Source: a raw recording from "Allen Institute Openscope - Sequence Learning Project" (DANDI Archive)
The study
Head-fixed mice on a running wheel passively watch three 2 s greyscale natural movie clips (A, B, C) while a multi-plane two-photon microscope images four visual cortical areas at two depths each. It asks whether cortical neurons come to predict a learned sequence, and whether this is common to several areas.

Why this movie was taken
It is one of many recordings made before, during and after training, not chosen for its content. This excerpt is from a training session, about 40 min in, repeats 404-414 of 500 of A-B-C; two earlier training sessions are on record. Awake male mouse 680787, 102 days old, Cux2-CreERT2;Camk2a-tTA;Ai93(TITL-GCaMP6f); primary visual cortex (V1), 169 µm deep. GCaMP6f in upper-layer excitatory neurons brightens when a cell fires. Left: fluorescence. Right: dF/F against each pixel's median in this clip, 0% black to +25% white; only increases show, and steadily bright objects stay dark. Flickering speckle is noise. 142 frames over 0-59.26 s, about 0.42 s apart, each averaging 4 raw frames; pixels 1.2 µm; smoothed; motion-corrected by the authors. Clips follow back to back, with A at 0.8 s, B at 2.8 s, C at 4.8 s, then every 6 s each. Recorded running speed is 0 cm/s throughout.

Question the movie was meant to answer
Does fluorescence in this V1 field change during the repeated sequence, and if so where and when relative to the clips?

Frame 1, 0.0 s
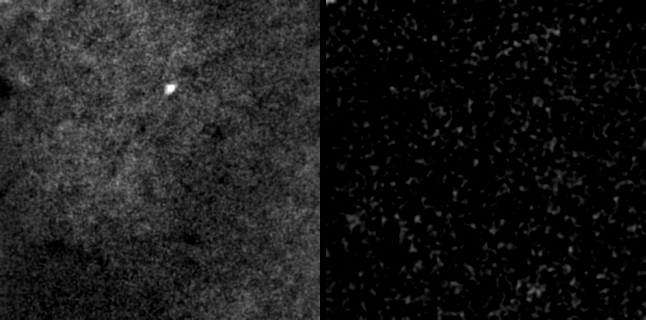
This is layer 2/3 of mouse V1, where Cux2-lineage excitatory neurons carry GCaMP6f. Visual input reaches these pyramidal cells mainly through layer 4, along with feedback from higher areas and local recurrent and inhibitory connections. When a cell spikes, calcium enters through voltage-gated channels and binds GCaMP6f, which brightens within about a tenth of a second and fades over several tenths or longer, so one burst should span a frame or more here. In other V1 recordings, natural movies drive sparse firing, with each neuron preferring a few moments. After hundreds of A-B-C repeats, the circuit could simply respond to each clip's content, adapt to it, or anticipate the next clip; the timing of any signal relative to the clips is the first clue.

Right now the mouse is still and the last 0.8 s of clip C is playing. No neuron is clearly active: dF/F holds only scattered speckle, with no convincing soma-shaped rise. The diffuse baseline glow is probably mostly neuropil, the mesh of labelled dendrites and axons, and its dark patches are probably vessels or their shadows. One compact body is intensely bright yet silent in dF/F, so it is not firing above its usual level; it may be an indicator-overfilled cell or autofluorescent material.

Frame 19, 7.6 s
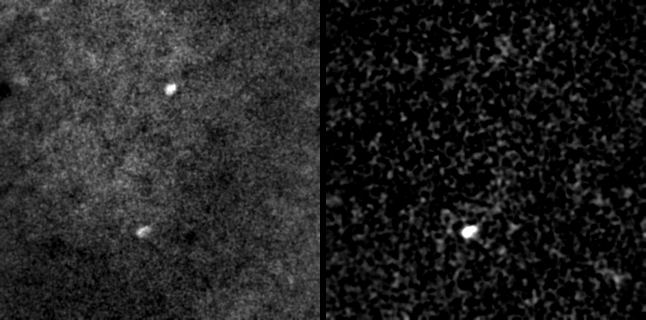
Layer 2/3 neurons now fire at different moments of the sequence, alone or in small groups, while most of the labelled population stays quiet. At 0.8 s, on the C-to-A boundary, one soma exceeds the dF/F scale and is gone a frame later. Late in clip A (2.1-2.5 s) another brightens moderately and fades by early B. From 0.6 s into B a further soma climbs over three frames; at its peak, 4.2 s and 1.4 s into B, two or three cells at and near the field's edge are bright with it, so this moment of B may drive several neurons at once. By 7.6 s, 0.8 s into the next A, a cell not seen active before exceeds the top of the dF/F scale and stands out in raw fluorescence, probably after a burst of spikes.

Different cells at different moments fit sparse tuning to movie content, but one occurrence each cannot separate that from spontaneous firing or anticipation. The tests are whether the 7.6 s cell fires again near 13.6 s, and the B group near 10.2 s.

Background dF/F also rises slightly across the field in B, late C and A. This could be shared neuropil activity or a small imaging change; it favours no single clip so far.

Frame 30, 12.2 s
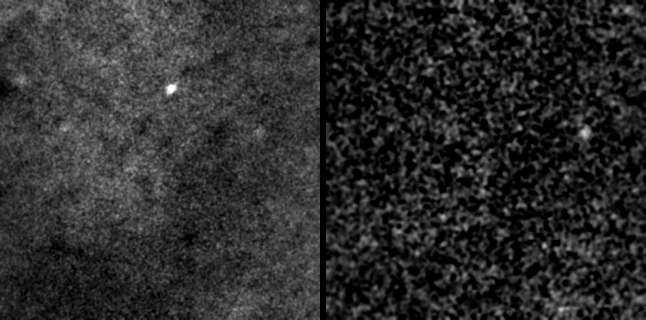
Layer 2/3 activity passes from one small set of neurons to another, each episode brief, and clip B now brings the first returning neurons. The 7.6 s cell has fallen back by 8.0 s (1.2 s into A), and by 8.4 s a different neuron exceeds the dF/F scale. Three spots are up at 8.8 s, on the A-to-B boundary; few or none are clear at 9.2 s. At 10.1 s, 1.3 s into B, three somata brighten together with a cell at the field's edge. That edge cell was also up at 4.2 s, 1.4 s into the previous B, and the soma that led that group shows a weak rise again. By 10.5 s the three have faded and two others are up, as expected for GCaMP6f decay after short bursts.

Two occurrences at the same moment of B favour drive by its content, though chance is not yet excluded.

A corner cell brightens at 11.3 s, 0.5 s into C. The faint soma at 12.2 s, 1.4 s into C, is at the position of the strong 8.4 s cell. If it is the same neuron, it may prefer features found in both A and C, or fire spontaneously.

The diffuse background is raised at 11.3 and 12.2 s, both in C, which could reflect neuropil or an imaging change.

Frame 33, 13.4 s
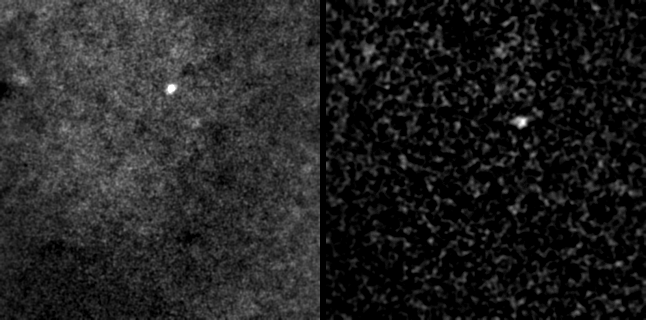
A single layer 2/3 neuron fires early in clip A, after a short lull. The soma active late in C has dropped into the noise by 12.6 s, so its event was small and brief. No cell is clearly active at 12.6 s or at 13.0 s, 0.2 s into A. At 13.4 s, 0.6 s into A, one soma rises close to the top of the dF/F scale and shows faintly in raw fluorescence, probably after a short burst of spikes.

The burst comes close to the phase of A at which the 7.6 s cell was bright one repeat earlier, but it is a different neuron, about 150 µm away, and the 7.6 s cell itself stays quiet. That cell therefore fails its first repeat test. The new cell's rise after A begins fits a response to early A content better than firing in anticipation of A, but a spontaneous burst remains possible.

The diffuse background falls by 12.6 s, while C is still playing, and stays low into A, so neither the end of C nor the start of A brings a field-wide rise here.

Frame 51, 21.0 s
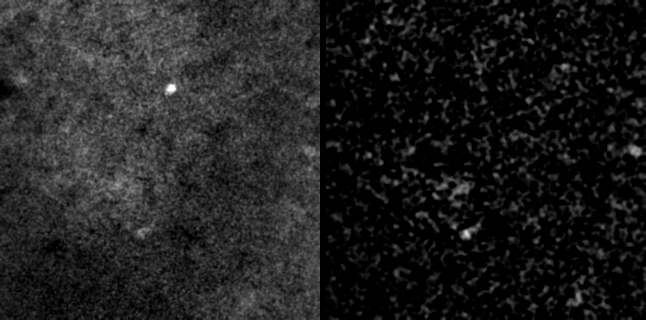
Layer 2/3 now repeats a response to clip A. At 13.9-14.3 s, 1.1-1.5 s into A, two separated somata far exceed the dF/F scale; one is the neuron that was strong at 8.4 s, 1.6 s into the previous A. The same cell at the same moment favours drive by A's content over spontaneous firing. An edge cell joins at 14.3 s and stays up until about 16.4 s, late in B, which outlasts GCaMP6f decay after one burst, so it probably kept firing across the boundary.

Near the end of B one of the 10.1 s somata rises weakly. Two other cells appear 0.4 s into C, and by 18.5 s none is clear.

At 19.8 s, 1.0 s into A, four separated neurons are bright together, probably sharing input. The 8.4 and 14.3 s neuron gives only a weak signal in this A, so its response varies greatly in strength. One new soma exceeds the scale at 20.2 s, and at 20.6 s, just before B, a second edge cell does so with a few weaker cells.

By 21.0 s, 0.2 s into B, the edge cell is fading beside a diffuse patch, perhaps active dendrites, and the 7.6 s neuron is up weakly, at another phase than before. The edge cell rose before B began, so late-A drive or anticipation fits, not B's onset.

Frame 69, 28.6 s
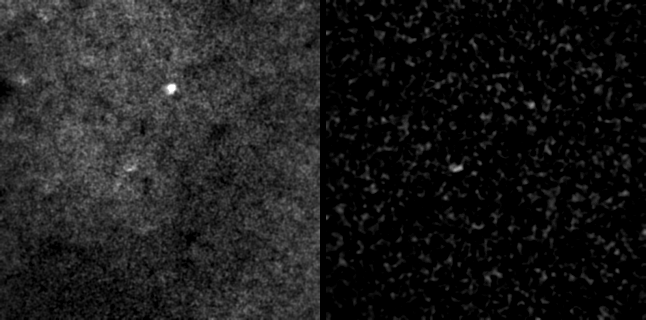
The layer 2/3 network repeats itself: neurons from earlier repeats return at their own moments of B and A. At 22.3 s, 1.5 s into B, two neighbouring somata brighten, both members of the trio at 10.1 s, 1.3 s into B; one has a dark centre, as expected when GCaMP6f fills cytoplasm but not nucleus. A corner cell is up with them. In the next B the neighbour rises weakly at 28.2 s, and at 28.6 s, 1.8 s into B, a smaller signal appears within the ring-shaped soma. The pair is probably driven by late-B content with variable strength and a little jitter.

Clip A does the same. At 26.1 s, 1.3 s into A, three scattered cells are up; two are the strong pair of 14.3 s, 1.5 s into A. At 26.9 s, on the A-to-B boundary, a row of modest signals and an edge cell appear where activity was seen at 20.6-21.0 s.

Between these, a small spot rises 0.3-0.7 s into C, then one soma exceeds the dF/F scale at 24.8 s, on the C-to-A boundary. That soma was active at 2.1-2.5 s, late in A, so it is not confined to one moment.

In other V1 work, layer 2/3 responses to a repeated movie are similarly sparse, timed episodes with unstable gain (PMC8397750).

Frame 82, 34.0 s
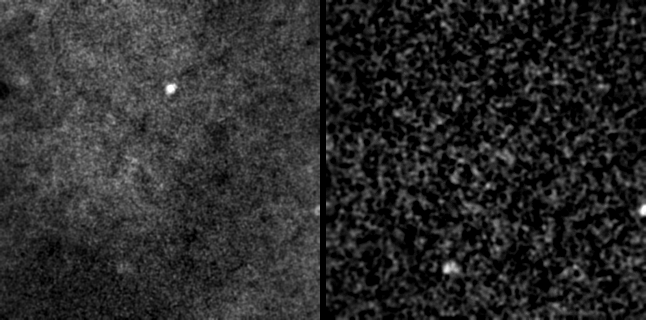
Layer 2/3 goes through a quiet stretch of nearly a whole A clip before two returning neurons fire in mid-B. The ring-shaped late-B cell is back at baseline by 29.4 s, 0.6 s into C. Late C brings only weak, scattered spots, and 0.3 s into A there is one faint spot. That weakens a reliable response at the C-to-A boundary: a burst as strong as at 24.8 s should probably still show. No cell is clear at 32.4 or 33.2 s, so the pair that fired 1.1-1.5 s into A at 14.3 and 26.1 s skips this repeat; its response is timed but unreliable.

At 34.0 s, 1.2 s into B, an edge cell reaches the top of the scale and a distant soma brightens, both also visible in raw fluorescence. These are the edge cell and the soma first active together near 4 s, 1.0-1.4 s into B. The edge cell has risen near this phase in most B clips, the soma more weakly. They are good candidates for neurons locked to B content.

The ring-shaped soma shows nothing beyond background here. Background dF/F is slightly raised in C and mid-A, low at the end of A and in early B, and up again by mid-B; neuropil activity could contribute.

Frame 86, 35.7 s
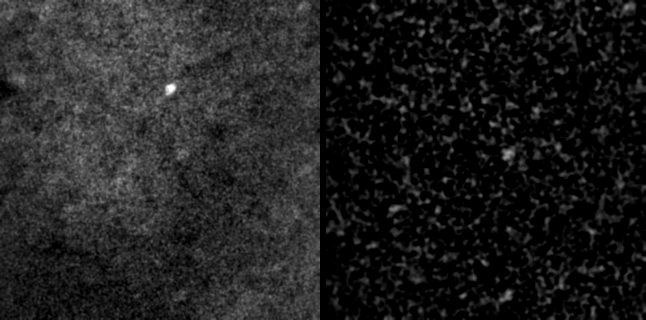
Layer 2/3 neurons fire together early in clip C, some of them for the second time. Both 34.0 s cells have faded by 34.5 s, 1.7 s into B, and no soma is clearly up then, so the ring-shaped late-B cell skips this repeat.

No cell stands out 0.1 s into C. By 35.3 s, 0.5 s into C, two separated somata exceed the dF/F scale and show in raw fluorescence, with a weaker cell beside one and another in a corner. The central soma, which has a short tapering extension, possibly a proximal dendrite, lies where a small spot rose 0.3-0.7 s into C at 23.1-23.5 s. The other strong soma, with a weak spot at the opposite border, matches the two cells seen 0.4 s into C at 17.2 s. By 35.7 s only faint remnants persist, as expected after short bursts. Starting after C's onset at the same phase as before fits drive by early-C content better than anticipation, although these cells were silent in most C clips.

Background dF/F rises and falls between neighbouring frames in C. In B it has been raised about 1.0-1.5 s in and lower by the clip's end in each repeat so far, so part of it may follow the movie.

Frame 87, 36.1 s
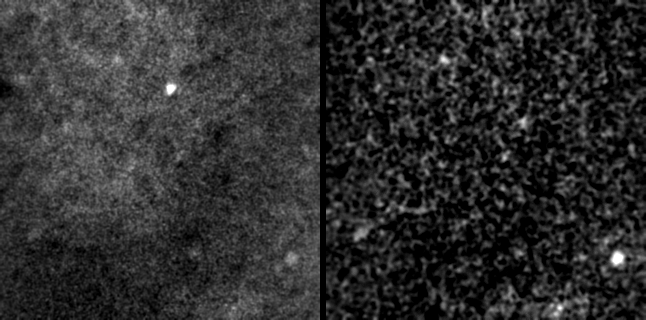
Layer 2/3 activity moves to a new neuron as clip C plays on. At 36.1 s, 1.3 s into C, one soma far from the earlier central cell exceeds the dF/F scale and shows in raw fluorescence, although nothing stood out there 0.4 s before. Such a rise within one frame probably reflects a burst of spikes, with calcium entry quickly loading GCaMP6f. Meanwhile the central cell's remnant has nearly sunk into the background, which fits indicator decay without further strong firing.

A weaker patch at the field's edge and a few faint spots also rise; these could be less active cells, dendrites or noise. The strong cell did not join the early-C group, so cells are recruited at different moments within one clip, as sparse tuning to changing content would predict. Spontaneous firing remains possible; the test is a repeat near 42.1 s.

Background dF/F is up again from 35.7 s, still within C, so this shift does not mark a clip change.

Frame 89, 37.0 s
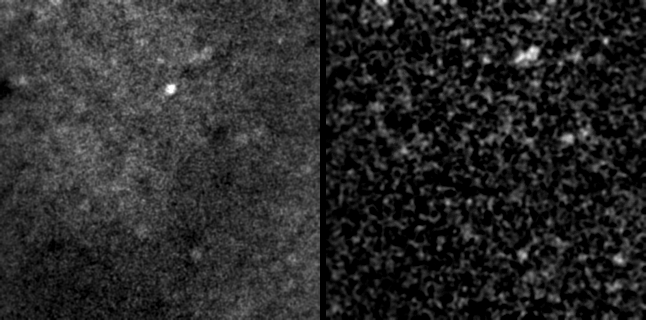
Layer 2/3 activity passes across the C-to-A boundary in a relay of different neurons. The strong 36.1 s cell is still bright at 36.6 s, 1.8 s into C, and only a weak remnant is left by 37.0 s, consistent with one burst and GCaMP6f decay, perhaps with a few extra spikes. A second soma rises at 36.6 s, visible in raw fluorescence too, and has largely faded one frame later. This is the 7.6 s neuron, which fired 0.8 s into A there and weakly at the start of B at 21.0 s, so it is not tied to a single moment of the sequence.

At 37.0 s, 0.2 s into A, an elongated two-lobed signal appears beside a dark, probably vascular, patch and shows in both panels. It is probably two touching somata firing together, or one soma with a proximal dendrite. A weaker pair and a cell at the field's edge also rise. Visual delay and indicator rise leave just enough time for a response to A's onset, but late-C drive, anticipation or spontaneous firing fit as well. The test is a repeat near 43.0 s.

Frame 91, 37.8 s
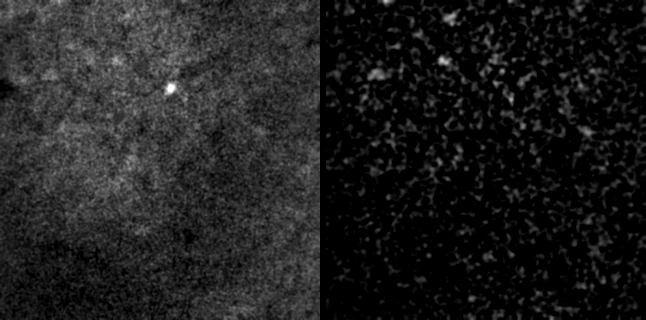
Layer 2/3 activity at the start of clip A is brief, and most of the network soon falls quiet. The two-lobed signal and the weaker pair are gone by 37.4 s, 0.6 s into A. That fits a few spikes followed by GCaMP6f decay, although the simultaneous fall in background means a small focus shift could exaggerate the loss.

The cell at the field's edge does the opposite: already up at 37.0 s, it exceeds the dF/F scale at 37.4 s and is only a remnant by 37.8 s. It probably kept firing or fired again after A began, so early-A drive is plausible, though its first rise was too close to the boundary to rule out late-C drive.

By 37.8 s, 1.0 s into A, about three separate spots rise modestly, faintly matched in raw fluorescence, probably weakly active somata. The same phase drew a stronger group at 19.8 s, but none of those four neurons is up now, so that group was not a reliable response to A.

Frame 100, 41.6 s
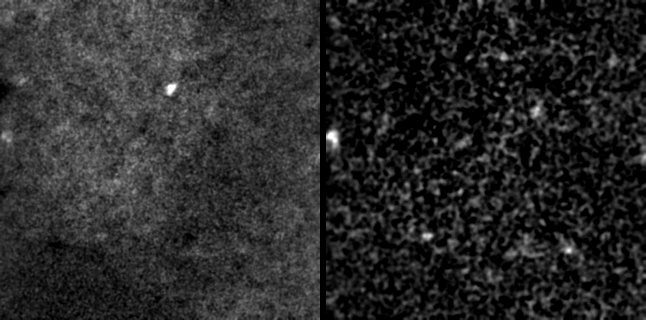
Layer 2/3 hands activity through a chain of mostly familiar neurons, each at its own moment. At 38.2 s, 1.4 s into A, two distant somata far exceed the dF/F scale: the same pair that fired 1.1-1.5 s into A at 14.3 and 26.1 s. A third coincidence makes locking to A's content the best reading, with strength that varies between repeats.

By 38.7 s, about 0.1 s before B, a strong soma and a dimmer neighbour are up, in the patch that was weakly active at this boundary at 20.6 and 26.9 s; one of the pair lingers as a remnant. Late-A content or anticipation could drive them.

A compact spot nearby stays bright through 40.3 s, with a trace at 41.2 s. That outlasts one burst's GCaMP6f decay, so this small soma or dendrite probably kept firing through B.

From 39.5 s the mid-B soma of 4.2 and 34.0 s climbs again, with the mid-B edge cell at 39.9 s. At 40.3 s, 1.5 s into B, a second strong cell of the 4.2 s group and one of the late-B neighbours are bright too. B is thus recalling largely the same neurons.

From 40.8 s, at the very end of B, a ring-shaped edge soma dominates, and it or an adjoining cell is still up at 41.6 s. The strong early-C response of 35.3 s does not recur.

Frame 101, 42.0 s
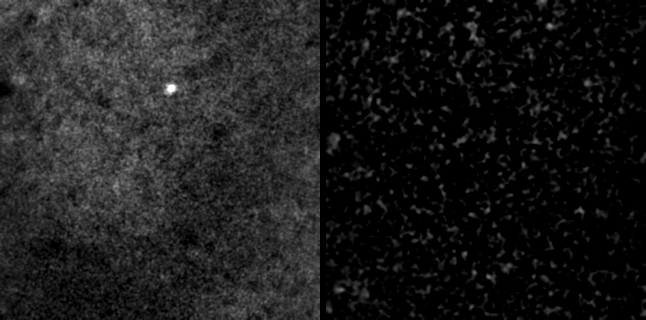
Layer 2/3 drops into a lull midway through clip C, with no neuron clearly firing at 42.0 s, 1.2 s into the clip. The ring-shaped edge soma, which dominated the previous three frames, is now only a faint remnant. This fits the end of its burst, with calcium being pumped out and GCaMP6f releasing what it had bound. The few small spots elsewhere have sunk into the speckle, so they were weak events or noise.

The strong 36.1 s cell was bright at almost this phase of C one repeat earlier, but nothing comparable rises now. That weakens reliable mid-C tuning, though a response one frame later would still be close enough to count.

Background dF/F also falls across the whole field at once, still within C. The field does not shift sideways, so reduced neuropil activity could contribute, although a small change of focal depth cannot be excluded. Again, the shift marks no clip change.

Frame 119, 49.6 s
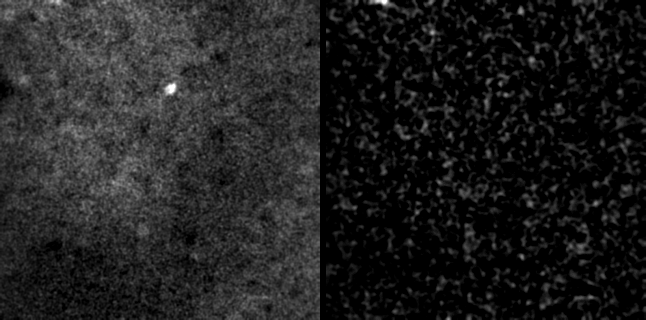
Layer 2/3 gives mixed answers in clip A, then recalls its B neurons. At 42.9 s, just after A's onset, several scattered somata are up. At 43.3 s, 0.5 s into A, an elongated soma exceeds the dF/F scale and shows in raw fluorescence, probably after a burst. It is the 7.6 s neuron, which fired 0.8 s into A there; but it also fired late in C at 36.6 s, so early A is at most one of its preferred moments. The two-lobed signal of 37.0 s came from a different place, about 230 µm away, and does not recur. At 49.6 s, 0.8 s into the next A, the 7.6 s neuron's site shows at most a patch that barely clears the speckle.

At 45.8-46.2 s, 1.0-1.4 s into B, the mid-B soma and the mid-B edge cell fire once more, with one late-B neighbour weakly up. At 47.1 s, 0.3 s into C, the corner cell of 11.3 s returns at nearly the same phase. None is clear late in C. At 49.2-49.6 s, 0.4-0.8 s into A, the edge cell that peaked 0.6 s into A at 37.4 s is strong again, which fits early-A drive that fails in some repeats.

Background dF/F is very low through most of the first A and at the end of B, then higher from mid-C.

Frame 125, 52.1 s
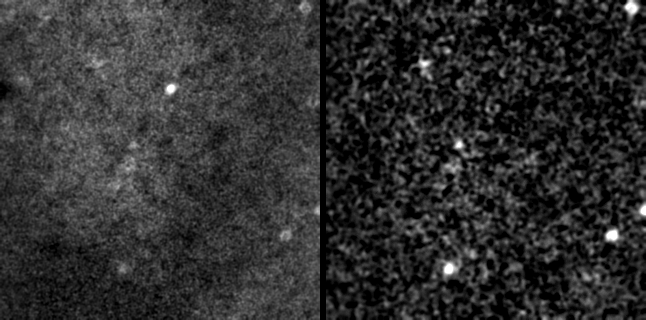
Layer 2/3 produces two brief waves, one as A gives way to B and one well into B, and both recruit neurons seen at those moments before. At 50.0 s, 1.2 s into A, several cells are modestly up, one of them from the A pair of 38.2 s. At 50.9 s, 0.1 s into B, one soma far exceeds the dF/F scale with about five weaker cells. The strong soma is the one that fired at this boundary at 38.7 s, and an edge cell and others were up here at 20.6 or 26.9 s. It is too soon for a response to B, but recurrence makes chance unlikely; late-A drive or anticipation remains. The soma is still up at 51.3 s and gone by 51.7 s, as expected for GCaMP6f decay after one large burst.

At 52.1 s, 1.3 s into B, the mid-B soma and mid-B edge cell are bright yet again, with the corner soma of 22.3 s, a cell last up at 21.9 s, and one strong newcomer. The same neurons returning at the same moment is good evidence that B's content drives them.

A compact spot appears at 50.4, 51.7 and 52.1 s. It lies where one stayed bright from 38.7 to 40.3 s, so this small soma or dendrite is probably active repeatedly across the A-to-B stretch.

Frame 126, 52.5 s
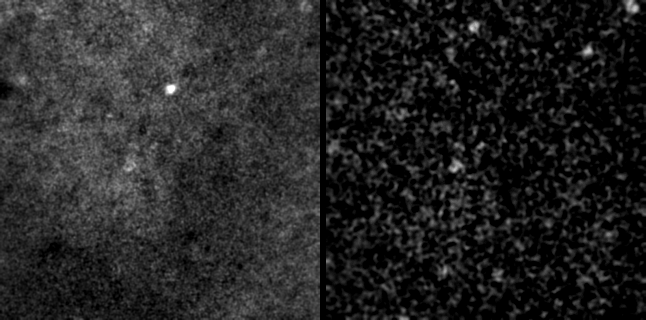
The mid-B group in layer 2/3 switches off almost together, while late-B neurons take over modestly. By 52.5 s, 1.7 s into B, the strong newcomer, the mid-B soma, the mid-B edge cell and the compact spot have sunk to or near the speckle; only the corner cell stays clearly up, dimmer. This fits a brief shared volley followed by GCaMP6f decay, perhaps with local inhibition cutting it short. Background dF/F falls too; the field does not shift sideways, but a slight change of focal depth could exaggerate the loss.

Next to the vanished compact spot, the ring-shaped soma holds or slightly gains signal. It is the neuron active at 10.1, 22.3 and 28.6 s, 1.3-1.8 s into B, so it probably prefers slightly later content than the mid-B cells. Two distant spots also rise modestly; one lies where a cell was up at 10.5 s, at this same phase of B.

The handover from mid-B to late-B neurons thus follows the order seen in earlier repeats, which is what a chain of cells tuned to successive frames of one clip would produce.

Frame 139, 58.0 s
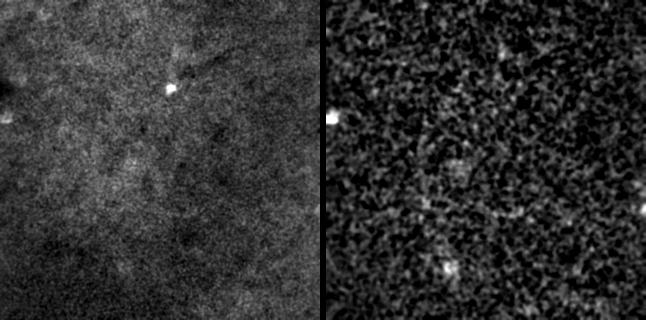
Layer 2/3 goes from a burst in early C through a lull to a strong group at the A-to-B boundary, then to its mid-B neurons. At 53.4 s, 0.6 s into C, the compact spot beside the ring-shaped soma fires again and exceeds the dF/F scale, and the corner cell active 0.3-0.5 s into C at 11.3 and 47.1 s returns. The compact spot is gone by 54.2 s, when a weak signal appears where the 36.1 s neuron fired, at nearly the same phase of C.

No cell is clear at 55.5 s, 0.7 s into A; the early-A edge cell of 37.4 and 49.2 s skips this repeat.

At 56.7 s, about 0.1 s before B, one soma and an edge cell far exceed the dF/F scale and two others are up. All were active at this boundary before (20.6, 26.9 or 50.9 s), though another of them was then the strongest. The ensemble is timed, but its gain differs between members and repeats. By 57.2 s only a trace is left.

At 58.0 s, 1.2 s into B, the mid-B edge cell and mid-B soma fire again, with an opposite-edge cell last clear in mid-B at 28.2 s and a faint patch over the ring-shaped soma. Background dF/F rises too, as it often has about 1 s into B, so neuropil may inflate the weaker signals.

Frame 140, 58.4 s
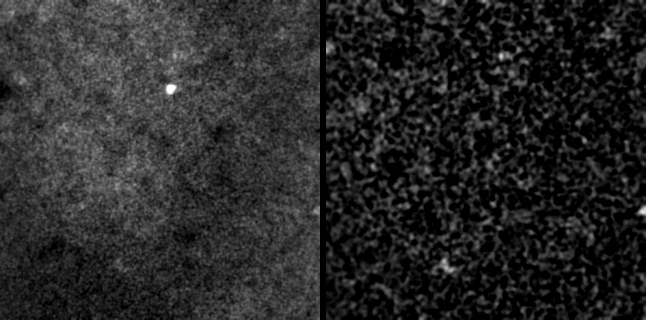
The mid-B group in layer 2/3 breaks up within one frame, and its members fall at different rates. By 58.4 s, 1.6 s into B, the strong cell at one side edge has vanished from both panels, the mid-B soma is down to a small remnant, and the patch over the ring-shaped soma is lost in speckle. Only the mid-B edge cell on the opposite side stays clearly up, so it probably fired later or longer. The remnant fits GCaMP6f decay after a brief burst.

The side-edge cell's complete loss is less simple, because a signal above the scale should probably leave some trace after 0.4 s. The field does not move sideways between these frames, so a very short burst, or a slight change of depth, is more likely than the cell sliding out of view. Background dF/F also falls, as at 52.5 s, and could be exaggerating the fading of the weaker signals.

The mid-B soma and edge cell have now fired about 1.0-1.4 s into B in most repeats and faded by the end of the clip. This recurring, brief rise supports drive by B's content. Ahead of C there is only a faint patch or two.

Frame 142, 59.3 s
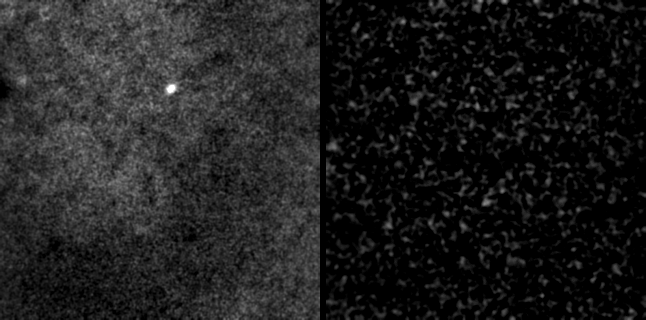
A few layer 2/3 neurons fire as B gives way to C, then the network falls quiet. At 58.8 s, about at C's onset, an edge cell and two other soma-sized spots rise moderately, while the last mid-B cells have faded. The edge cell is the ring-shaped soma that rose at 40.8 s, and a second spot also rose then, on the same B-to-C boundary, so chance firing becomes less likely. Visual delay and indicator rise make a response to C unlikely; late-B drive or anticipation fits better.

By 59.3 s, 0.5 s into C, only a faint trace of the edge cell remains, as expected after few spikes. The early-C responses of 35.3 and 53.4 s do not recur; low background may hide weak signals.

Over these repeats, V1 shows sparse, brief activity in which many neurons return at their own moment of the sequence, with strength that varies from repeat to repeat. The mid-B soma and edge cell are the most reliable, followed by the late-A pair and the A-to-B boundary group; C is represented more weakly. Clip locking is therefore shown, but learned prediction and adaptation cannot be judged from this recording alone.

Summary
Layer 2/3 pyramidal neurons in V1 integrate visual, feedback and recurrent input. Their spikes let in calcium, which brightens GCaMP6f for some tenths of a second. Throughout this minute the mouse sat still and firing was sparse, so most labelled neurons stayed near baseline, and most signals faded within one or two frames. Yet the same neurons kept returning at their own moments. A soma and an edge cell rose about 1.0-1.4 s into B in eight and nine of ten repeats (clearest at 4.2, 34.0, 39.9, 46.2, 52.1, 58.0 s), two neighbours slightly later in B in about half (10.1, 22.3, 28.6 s), and a distant pair 1.1-1.6 s into A (14.3, 26.1, 38.2 s). A group fired at the A-to-B boundary (20.6, 26.9, 50.9, 56.7 s). Response strength varied greatly and cells often skipped repeats, as in other V1 movie work, where episodes are stable in time but not in gain (PMC8397750). Lulls came between, for instance at 32.4-33.2, 42.0, 55.5 and 59.3 s. One intensely bright body never reported activity.

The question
Yes. Fluorescence changes in single neurons and small groups, time-locked to the clips. Activity patterns across the field resemble each other most at delays of about 6, 12, 18, 24 and 30 s, the sequence period and its multiples. Similarity at matched moments was about 0.05, against 0.01 on average and never above 0.025 when the timing of repeats was shuffled. Locking was strongest in B, then A, and weak in C. Of 85 active sites, 21 were phase-locked at p < 0.01, where about one is expected by chance. The same field two days and one day earlier resembled this one most at the same moments of the same clips. In the random-order recording, presentations of the same clip also resembled each other more than chance, so clip content explains much of the locking without a learned order. Anticipation may still contribute at boundaries (38.7, 50.9, 56.7 s), and any effect of training cannot be judged here. Comparing all 500 repeats with reordered and omitted clips would decide.

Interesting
1. Shared gain. The two late-A neurons, about 190 µm apart, tend to be strong or weak in the same repeats (correlation about 0.77 over ten): strong at 14.3 and 38.2 s, silent or weak at 32.4 and 44.1 s. They could share a fluctuating input or a brain-state change. Low to moderate confidence, with ten repeats and pairs picked afterwards. Test: correlate their strength over all 500 repeats with pupil size.

2. A neuron with two moments. One of that pair also rises weakly about 1.4-1.6 s into C (12.2, 24.4, 30.3 s), and its site did so the day before. It may prefer a feature present in both clips. Moderate confidence. Test: map its receptive field and compare the two movie segments.

3. A field-wide signal that follows the movie. The background averages highest about 1.0-1.5 s into B and lowest around the A-to-B change, in this recording and the previous day's, and is low during blank grey screens. It could be movie-driven neuropil activity. A cause other than neural is not excluded, because the bright silent body tends to brighten in proportion. Test: compare with a calcium-independent fluorophore and other planes.

